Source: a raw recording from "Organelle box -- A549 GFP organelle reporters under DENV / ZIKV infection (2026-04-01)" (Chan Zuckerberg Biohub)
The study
Live A549 human lung adenocarcinoma cells, each well carrying one GFP-tagged organelle marker (SEC61B, TOMM20, EEA1 or CLTA), were imaged in 3D every 6 h on a spinning-disk confocal, either uninfected or infected with Dengue or Zika virus, with two replicate wells each. The virus dose is not given.

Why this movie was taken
It is one of 18 uninfected SEC61B fields (wells A1, A2), the reference for Dengue (A3, A4) and Zika (A5, A6) fields with the same marker and fixed contrast. No virus was added here. Left: GFP-SEC61B, marking endoplasmic reticulum, as a maximum projection that may not span the whole cell depth, gamma 0.7; the brightest parts can saturate. Right: one plane of label-free phase reconstructed from brightfield. Scale 0.352 µm per pixel. Only 4 frames, at 0, 6, 12 and 18 h after the first; in infected wells, filming began a few hours after virus addition. Cells can move, divide or detach unseen between frames. Bleaching, drift and focus are uncorrected. Fields of one well may overlap and are not independent replicates. The field was not chosen for what it shows and may be uneventful.

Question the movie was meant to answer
Without virus, do the ER marker's distribution and brightness, and the cells' shape and number, change over 18 h, and if so how?

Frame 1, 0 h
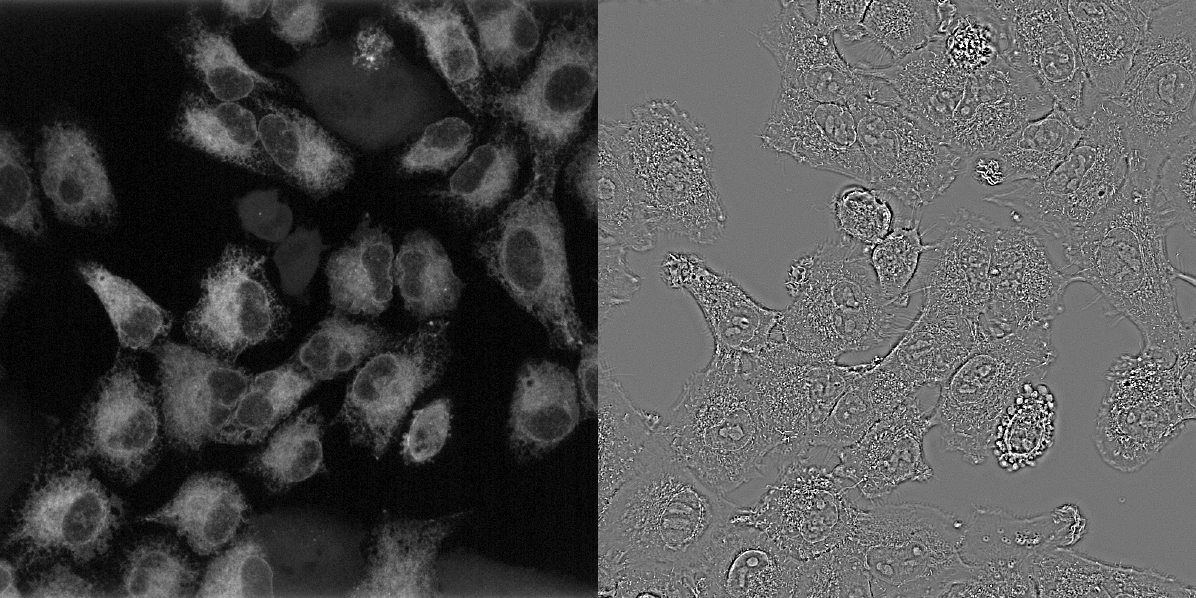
These A549 lung epithelial cells carry GFP on SEC61B, a small tail-anchored subunit of the translocon through which new secretory and membrane proteins enter the ER. The marker therefore outlines a continuous membrane system: the nuclear envelope, crowded perinuclear ER and peripheral tubules that microtubules help extend and that constantly remodel. Dengue and Zika are known to build their replication sites from ER membrane, so this virus-free field tests how much ER layout, brightness, cell shape and number vary on their own over 18 h.

At the start, most cells look spread and healthy. Their ER is dense beside the nucleus, rims it, and loosens into a lacy network at the margin, while the nuclear interior is dimmer. Phase shows an adherent, subconfluent population with roughly a sixth of the field still bare. Several cells show two nuclear profiles or a lobed nucleus, perhaps from incomplete division, though overlap in projection could mimic this.

The population is already uneven. A few cells, including one very large one and two small, compact ones, give only faint, diffuse signal without a reticulum, probably because they express little or no marker. Phase shows two nuclei pressed together in the very large cell, so it may have failed to divide. One compact, bright cell is covered in blebs, and a granular, marker-bearing body about 15 µm across lies over the edge of the very large cell, suggesting some baseline stress or death without virus.

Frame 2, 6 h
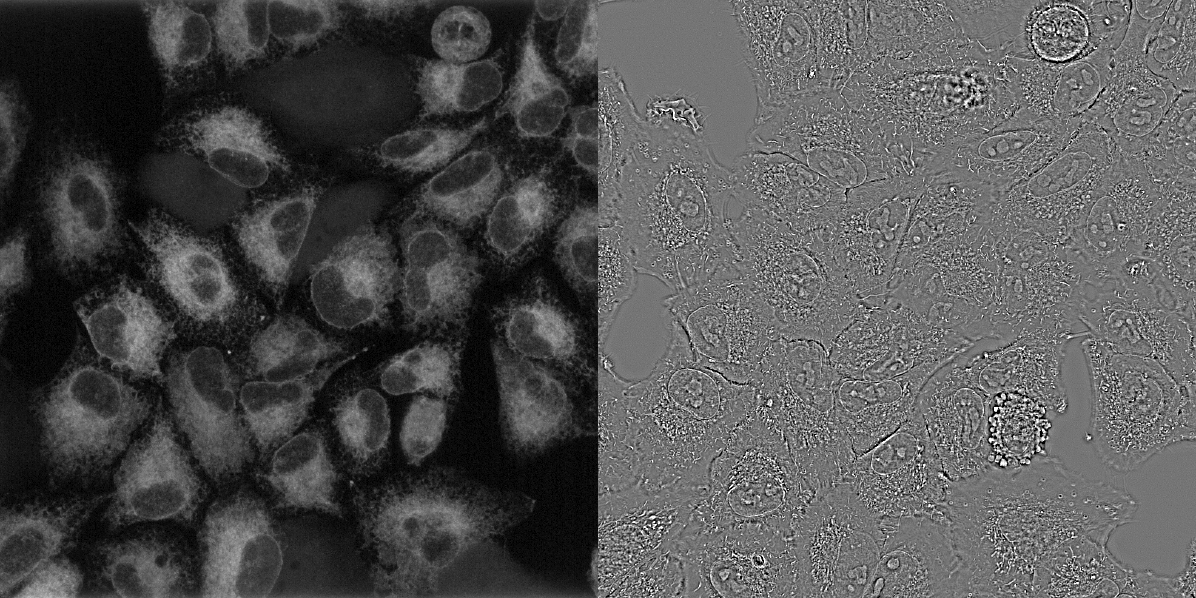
The monolayer is closing up while its ER keeps the same layout. Phase shows cells spread across much of the free space and meeting their neighbours, with bare area cut from about a sixth of the field to roughly a fifteenth. Spreading and migration could account for much of this; division probably adds to it. The ER is still densest on one side of the nucleus, often in the hollow of a kidney-shaped one, with lace outside. The typical signal within ER-bearing areas is within about 2% of its starting level, so neither bleaching nor a change in ER content is evident.

The two small, compact, faint cells are gone, and two flat, equally faint cells lie nearby. They are probably the same pair, possibly daughters re-spreading after mitosis; their low signal is thus a lasting, perhaps inherited, low-expression state.

One newly rounded cell has ER filling its outer region around a clear centre, which a thin fold of ER splits in two. No cleavage furrow is visible. This fits mitosis, though its stage is unclear and rounding before detachment is possible. A compact cell at the original blebbing site is still covered in blebs, now without a clear nuclear rim in the ER signal. Blebbing that lasts could mean slow death, but cells can also bleb and then spread again, so its fate is open.

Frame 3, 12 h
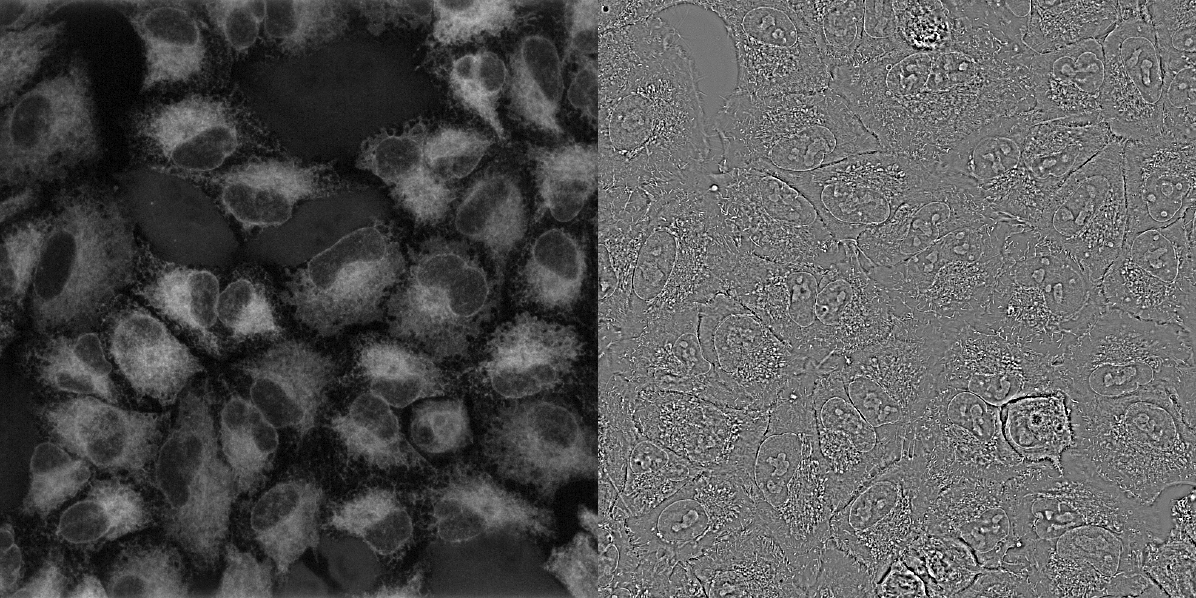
The monolayer has become nearly confluent through spreading, migration and probably division, while its ER keeps the same layout: dense beside the nucleus, lacy at the margin. Phase shows bare area now below about 1% of the field. Marker brightness still varies more between cells than over this interval.

Near the middle, two small, equally bright cells, nuclei abutting and ER massed on opposite sides, lie about where one bright cell stood. They are probably daughters that divided unseen and already have interphase-like ER. The rounded cell is gone. A small bright cell near its site has a deeply cleft nucleus, with ER in the cleft but one continuous outline in phase, so it is probably one lobed nucleus and not a pair; completed mitosis is possible but not shown.

The low-expression cells persist. At the lower edge, two compact, faint neighbours lie where a flat, faint cell was, perhaps recently divided daughters, which would support inherited low expression.

Where the blebbed cell stood, a compact cell now has a smooth outline and ER around a nucleus, with a dark-cored vesicle in its cytoplasm. It may be the same cell recovering, or a neighbour that took its place.

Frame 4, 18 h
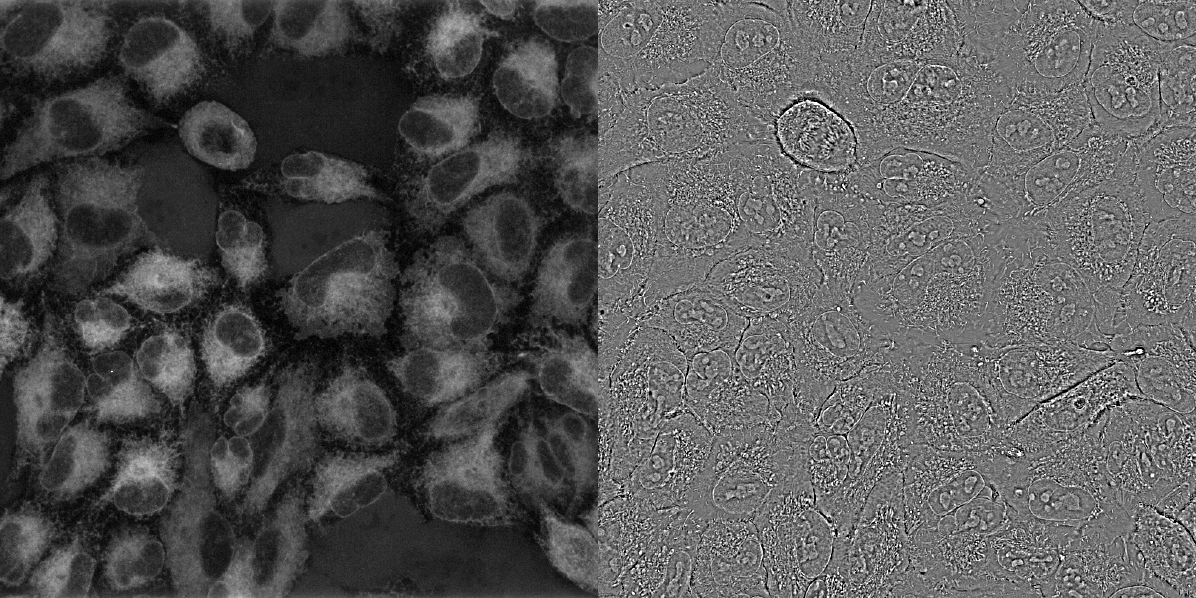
A cell is dividing in view: one newly rounded, slightly elongated cell is probably in anaphase. Phase shows two parallel bands of finger-like bodies, probably the separating chromosome sets, about 8 µm apart with smoother cytoplasm between them. No cleavage furrow has formed. SEC61B surrounds a cleared zone about 12 µm across that contains both bands, leaving the ER packed toward the cortex. In other human cells the mitotic spindle likewise sits in a zone largely free of ER (PMC9066052). Chromosomes and spindle are not labelled, so the stage rests on shape.

Elsewhere the interphase ER keeps its layout while cells pack into a continuous sheet with no bare area left. Where one cell with a cleft nucleus lay, two small neighbours now have matching ER brightness and deeply lobed nuclei. They are probably daughters with nuclear envelopes still irregular after mitosis. Each has ER massed beside its nucleus, and several other small cells look similar.

The faint, compact neighbours at the lower edge are no longer distinct; the broad faint area there holds several nuclei in phase. It may include those cells re-spread, but a flat faint neighbour was already present, so inheritance of low expression stays uncertain. Low expression persists at every time point. The compact cell at the formerly blebbed site is gone, but an elongated, spread cell close by carries a similar dark-cored vesicle and is probably the same cell. This favours recovery over death, if it was the blebbed cell.

Without virus, then, cell density and shape change far more than ER distribution or overall brightness; the baseline includes lobed nuclei, rounding, mitosis and non-reticular faint cells.

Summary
SEC61B belongs to the translocon through which new proteins enter the ER, so its GFP tag outlines the nuclear envelope, perinuclear ER and peripheral network. At 0 h, spread A549 cells formed a subconfluent layer, with ER dense beside the nucleus and lacy at the margin. By 6 h the cells had covered much of the free space, and one had rounded with its ER around a divided clear centre. By 12 h bare area was below about 1%, and a pair of small, matching cells stood where one bright cell had been, probably daughters. At 18 h the sheet was continuous, and one rounded cell was probably caught in anaphase: phase shows two bands, likely the separating chromosome sets, about 8 µm apart inside a zone cleared of ER. Spreading, migration and division drove this packing, though their shares cannot be separated. Interphase cells kept their juxtanuclear mass and outer lace throughout, so the network adjusts to each cell's changing outline; only rounded, mitotic-looking cells reorganized it. A blebbed cell at 0–6 h probably recovered and spread, but its identity across the gaps is not proven.

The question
Largely answered for this field. ER distribution shows no population-wide change: the brightest ER stays about twice the typical level at 0, 6, 12 and 18 h (ratio 2.0). In one Dengue field with the same marker, the same ratio rose from 2.2 to 2.8 by 12 h and 2.5 at 18 h, with bright juxtanuclear masses, so the measure can detect a change. Typical brightness within ER-bearing areas falls only about 4% over 18 h, which bleaching, focus or flattening could explain. Mean signal over the whole field rises because marked cells cover more of it. Differences between cells exceed any change over time. Shape and number change clearly: bare area drops from about a sixth of the field to none, and a count by eye, including cells cut by the edge, rises from about 41 to about 57, uncertain by a few. Division could supply that increase in 18 h, but movement into the field could add to it. A second field of this well and one of the other uninfected well show the same closing-up, brightness falling by at most about 5% overall and no bright ER masses spreading through the population. That makes this a useful baseline, though fields of one well may overlap.

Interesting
1. The very large, faint cell persists and shows two adjoining nuclei in phase at 0, 12 and 18 h. It may have failed cytokinesis and have low or no marker expression. Its diffuse signal fell by about a third as it spread, which thinning or bleaching could explain. Two overlapping cells are less likely, as both nuclei stay together. DNA and membrane stains, plus anti-GFP and anti-SEC61B, would test this.

2. A granular body with SEC61B signal overlies that cell's edge at 0 h. At 6 h phase shows coarse granules over its nuclear region, and at 12 h a compact round body of similar size beside its nuclei, both without the earlier bright marker signal; by 18 h none is evident. If these are one object, remains of a tagged neighbour may have been carried on the cell or engulfed and their GFP lost. This is a weak guess, since separate bodies could have come and gone. Frequent 3D imaging with a lysosome marker would tell.

3. ER often masses in the hollow of kidney-shaped nuclei, and some small, probably newborn cells have deeply lobed nuclei. A centrosome and its microtubules may gather membrane there and indent the nucleus; in HeLa cells, misplaced microtubules at the end of mitosis make nuclei re-form lobed (PMC4350100). The association is clear, the cause here unknown. Centrosome and Golgi labels, with brief microtubule depolymerization, would test it.

